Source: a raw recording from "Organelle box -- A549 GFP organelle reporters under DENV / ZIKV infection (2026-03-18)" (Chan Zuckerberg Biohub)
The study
Live A549 human lung adenocarcinoma cells, each well carrying one GFP-tagged organelle marker, were imaged every 6 h on a spinning-disk confocal under Dengue virus, Zika virus or no infection (two uninfected wells). The collection lets organelle reporters be compared across these conditions.

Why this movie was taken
It is one of nine fields from the Zika virus well, D6, for the RAB11A marker; it was not chosen for what it shows and may be uneventful. Left panel: GFP-RAB11A, a marker for recycling endosomes, as a maximum projection that may not span the whole cell depth; gamma 0.7, fixed contrast, brightest parts can saturate. Right panel: label-free phase of the same field, one plane, reconstructed from brightfield. 0.353 µm per pixel. Four frames, at 0, 6, 12 and 18 h after the first; filming began a few hours after virus was added, exact delay and dose not given. No channel reports which cells are infected. Cells can move, divide or detach unseen between frames. No correction for bleaching, drift or focus was added.

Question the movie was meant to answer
Do the distribution and brightness of GFP-RAB11A, and the cells' shape and number, change over 18 h in the Zika virus well, and if so how, compared with uninfected wells?

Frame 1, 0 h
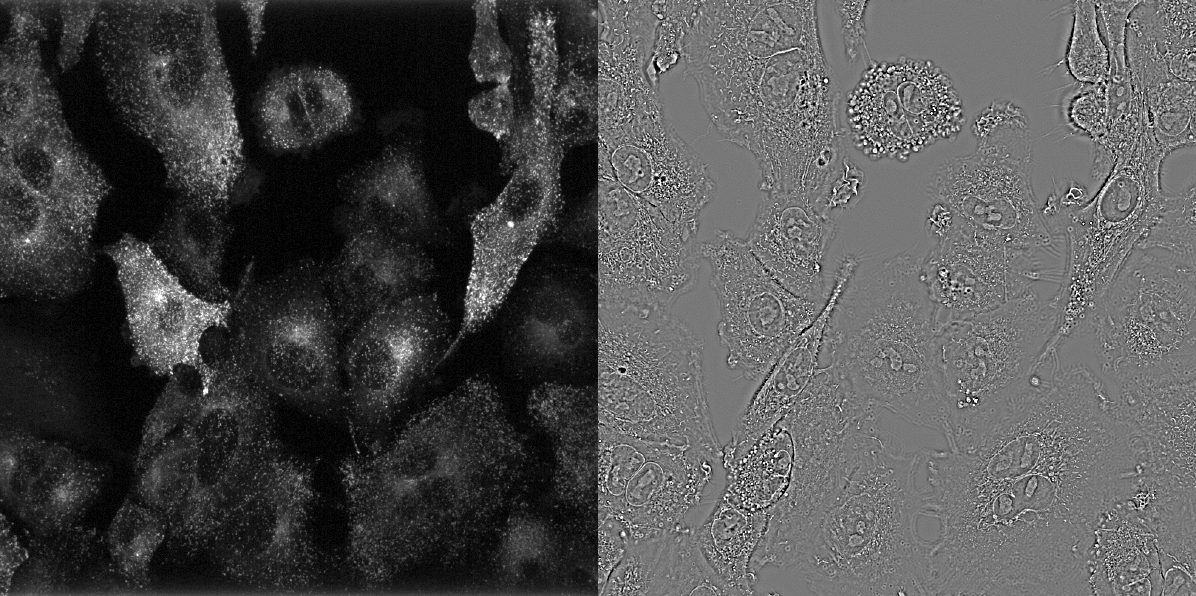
These A549 lung carcinoma cells carry GFP-RAB11A, a small GTPase that marks recycling endosomes. In other cells, RAB11A vesicles gather around the centrosome and travel along microtubules, returning internalised receptors and membrane to the surface. Zika virus enters by endocytosis and replicates on remodelled ER, so infection could disturb this traffic indirectly. The well is being followed to see whether RAB11A distribution, cell shape or cell number changes, and uninfected wells are needed to attribute any change to virus.

A few hours after virus addition, the recycling system looks organised. Most cells hold scattered puncta around an unlabelled nucleus, and two neighbouring central cells also concentrate RAB11A beside the nucleus, probably at the pericentriolar recycling compartment. Brightness varies widely between cells, and a spindle-shaped cell visible in phase is almost unlabelled, most simply because reporter expression differs; it does not identify infected cells.

One rounded cell is probably finishing division: phase outlines two nuclei, apparently already re-formed, on either side of a thin RAB11A-bearing line, likely the new boundary between daughters, and diffuse label collects on their outer sides, where the centrosomes should lie. A rounded cell with two nuclei could look similar. Its knobbly margin need not mean death. Most other cells are spread and attached, with open gaps between them and no widespread cell damage.

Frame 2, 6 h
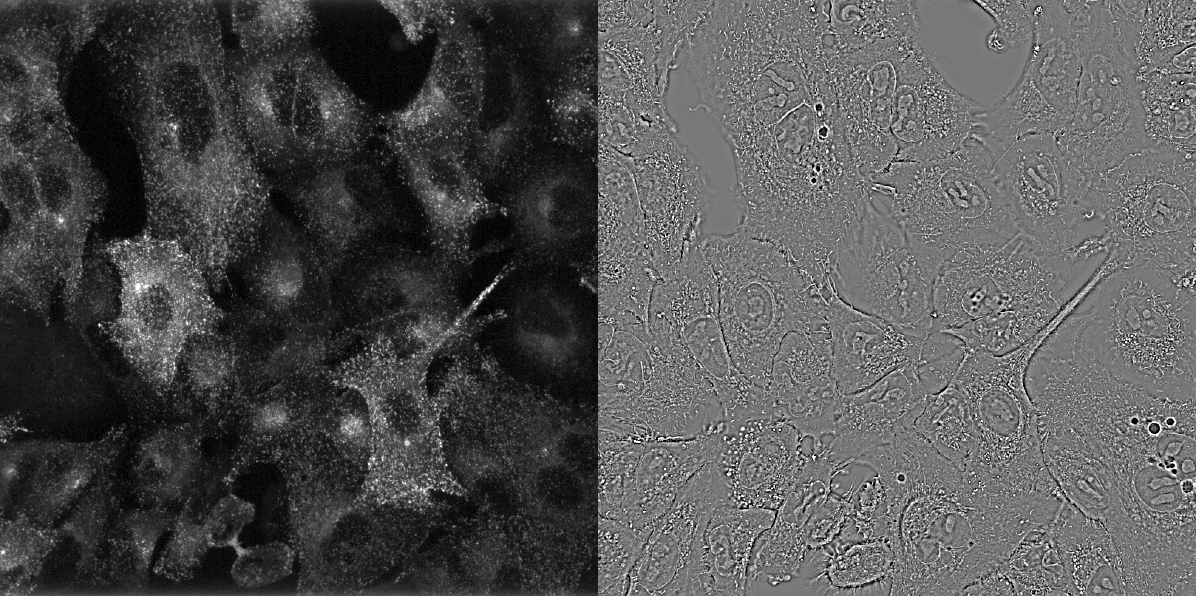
The dividing cell has flattened and its likely daughters lie side by side, which supports the earlier reading. A thin RAB11A-bearing line still runs between the two nuclei, probably their shared boundary, and RAB11A gathers on the outer side of each nucleus. In other cells, Rab11 endosomes enter the furrow and midbody and help abscission (PMC3310825); whether these daughters have separated cannot be seen. At the lower edge, two rounded cells new to a former gap are joined by a narrow neck rich in RAB11A, with roughly twice the signal of either body. They may be another pair of daughters still connected, or neighbours touching by bright edges.

The layer has also closed up sharply, through spreading, migration and probably divisions: RAB11A-labelled cells cover about 90% of the field, up from about 75%. The bright elongated cell has probably crawled toward the centre, its nucleus moving about 85 µm (near 14 µm/h): a similarly bright, broader cell now lies there, trailing a RAB11A-rich process back toward its former position, as a migrating cell does when its rear releases late.

Recycling endosomes remain scattered puncta, with compact juxtanuclear clusters in several cells, so no field-wide dispersal or collapse is evident. At least three cells contain conspicuous round vacuoles or droplets; these could reflect infection or ordinary stress, and smaller ones were present at 0 h. Nothing here is yet clearly viral.

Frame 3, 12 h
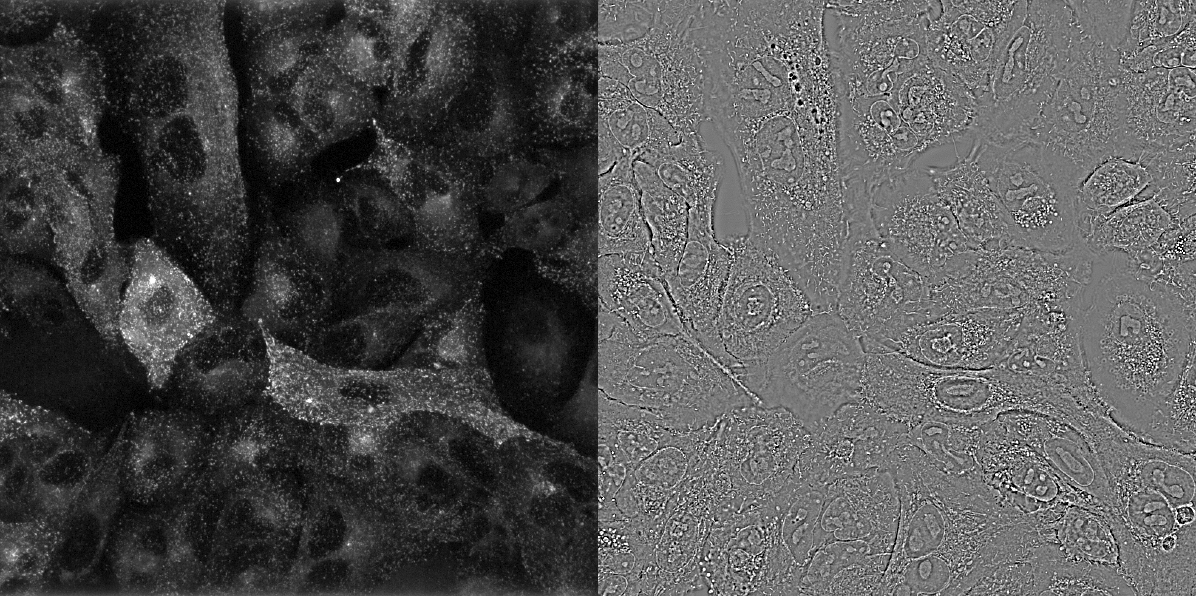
The layer keeps filling in while its recycling system stays organised. Cells have spread or moved into much of the upper and lower open space, leaving narrower gaps, and flattened cells now occupy the lower-edge gap where the two joined cells lay. The strongly RAB11A-positive migrating cell has probably lost its long upper process and re-polarised: the likely same cell is now stretched across the centre, with RAB11A puncta throughout its body. Its bright left-hand neighbour has shrunk from about 1,800 to 1,300 µm² and become diamond-shaped, but keeps a dense cluster beside the nucleus, probably pericentriolar. Elsewhere, puncta and juxtanuclear clusters persist, arguing against field-wide collapse.

The former daughters can no longer be picked out with confidence: several cells crowd their site, each with its own juxtanuclear RAB11A, and no conspicuous RAB11A-bearing line marks a boundary. Near the right edge, two closely apposed cells with similar dim label lie near the place of a single cell at 6 h. They might be new daughters, but their division was not captured.

The long upper cell now contains a row of about nine phase-dark droplets or vacuoles beside its two nuclei, up from about four. RAB11A does not visibly ring them, so they are unlikely to be swollen recycling endosomes. Lipid storage, stress or viral vacuolation remain possible. Large round vacuoles also persist in a cell at the right edge, but most cells have none.

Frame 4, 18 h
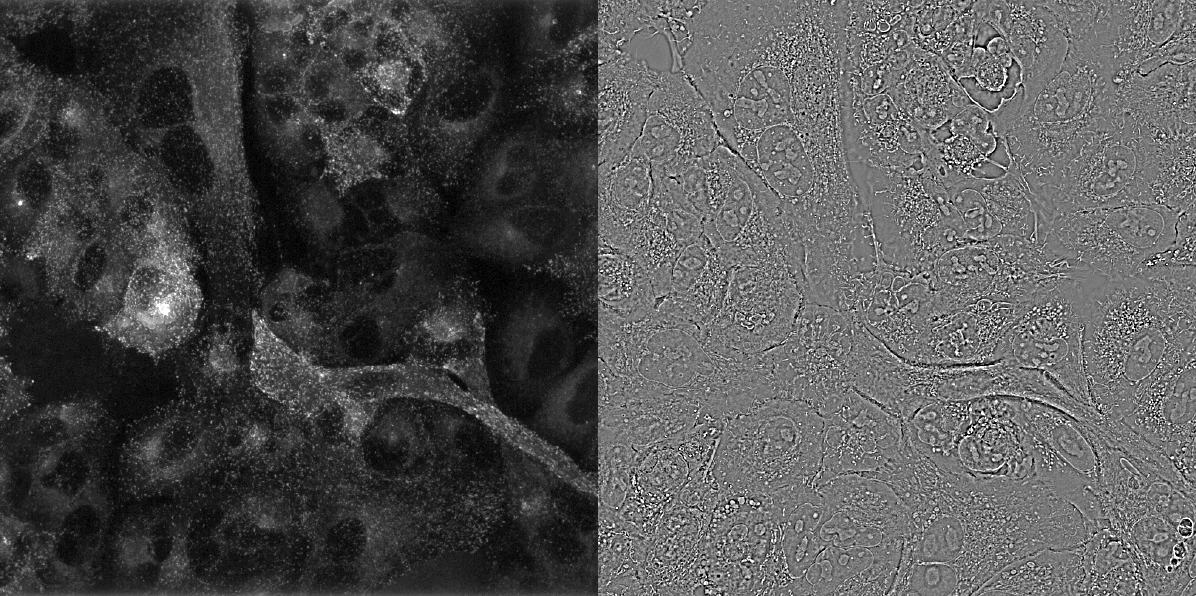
The monolayer is now nearly closed, and its recycling endosomes mostly remain puncta with juxtanuclear clusters. The former diamond-shaped cell has rounded its outline and gathered RAB11A into a larger patch against the nucleus, now on the opposite side from before. The densest label covers roughly three times the area it did at 12 h while the cell's mean signal is unchanged, so the label has been redistributed rather than increased. Its recycling compartment has probably concentrated around the centrosome, although local thickening or overlap could contribute. The elongated cell has narrowed around its nucleus, keeps a broad, fan-like left end and remains full of RAB11A puncta.

The two apposed cells near the right edge appear to have flattened, which fits new daughters. The row of droplets in the long upper cell is no longer visible; they may have been consumed or left the focal plane, so progressive vacuolation of that cell is not supported.

The clearest new change is in two upper cells. Each now has a compact, granular body bordered by large, smooth, clear compartments with sharp scalloped edges, absent from this place at 12 h. In the upper one RAB11A is concentrated in the body and outlines the outer edge, while the clear zones hold less; the lower may be the bright branched cell seen nearby at 12 h. The compartments may be giant vacuoles, or fluid-filled spaces left as the body pulled away from its edges. In neural progenitors and other cells, Zika causes massive ER-derived vacuolation (PMC9555206), so early cytopathic change is possible, but stress or detachment under crowding could also do this. Without an infection marker it cannot be assigned to Zika.

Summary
In other cells, RAB11A vesicles travel along microtubules, returning internalised membrane to the surface and helping daughter cells separate. In this well, that system stayed organised while the A549 layer filled in. At 0 h most cells held scattered RAB11A puncta, a few had juxtanuclear clusters, and a rounded cell was probably finishing division. By 6 h its likely daughters had flattened with a RAB11A-bearing line between them, two other rounded cells were joined by a RAB11A-rich neck, and most open substrate had been covered. A bright cell had probably crawled about 85 µm toward the centre, trailing a long process; by 12 h the likely same cell was stretched across it. Droplets beside the nuclei of a long upper cell became numerous at 12 h and were not evident at 18 h. At 18 h the layer was nearly closed, the bright left-hand cell held a large RAB11A patch against its nucleus, and two upper cells had compact bodies bordered by large clear compartments. Spreading, migration and probably division explain most of the change.

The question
Mostly no field-wide change beyond what uninfected wells show. RAB11A-labelled cells covered 73% of this field at 0 h, 91% at 6 h and 95% at 18 h; four fields from the two uninfected wells rose from 51–75% to 89–97%. Cell number probably rises too, but was not counted. RAB11A puncta stayed near 85 per 1,000 µm² of cell area (0 and 18 h), within the uninfected range (about 77–89), and mean signal over cells changed little (86 to 91, arbitrary units; uninfected fields went either way). The contrast of puncta over background fell slightly here and in every uninfected field, so it is not a viral signature. Cell shape changes in individuals. The possible difference is at 18 h: well-developed clear compartments around compact granular bodies occur in two cells here and at least one in a second Zika field. Four uninfected fields show rounded cells and one cell with a small clear pocket, but nothing as extensive. These are few cells, judged by eye, from one Zika well, with infected cells unidentified. In other work, Zika-infected A549 layers begin to round up and loosen at about 24 h after infection (PMC9431523), so this movie may stop near the onset.

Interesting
1. Two upper cells develop large clear compartments between 12 and 18 h. Zika causes massive ER-derived vacuolation in other cells (PMC9555206), but retraction or stress could leave similar spaces. The compartments are clear; their nature and cause are unknown. An ER marker, viral-protein staining and minute-scale z-stacks, scored blind across infected and uninfected wells, would test this.

2. The left-hand cell changes from a small juxtanuclear cluster (12 h) to a RAB11A patch about three times larger on the other side of its nucleus as it rounds (18 h), without a rise in mean signal. Recycling membrane may be gathering at a repositioned centrosome, before division or under stress or infection. The patch is clear; its cause is unknown. Centrosome and viral-protein staining would test this.

3. RAB11A marks a line between the likely daughters at 0 and 6 h, and a neck joining two rounded cells at 6 h; neither is evident at 12 h. Both may be recycling membrane delivered to new boundaries or bridges, or simply overlapping cell edges. I am moderately confident. A membrane dye and a midbody marker would distinguish these. The long upper cell keeps two nuclei throughout, but cells with two nuclei also occur in uninfected wells, so this need not be viral.

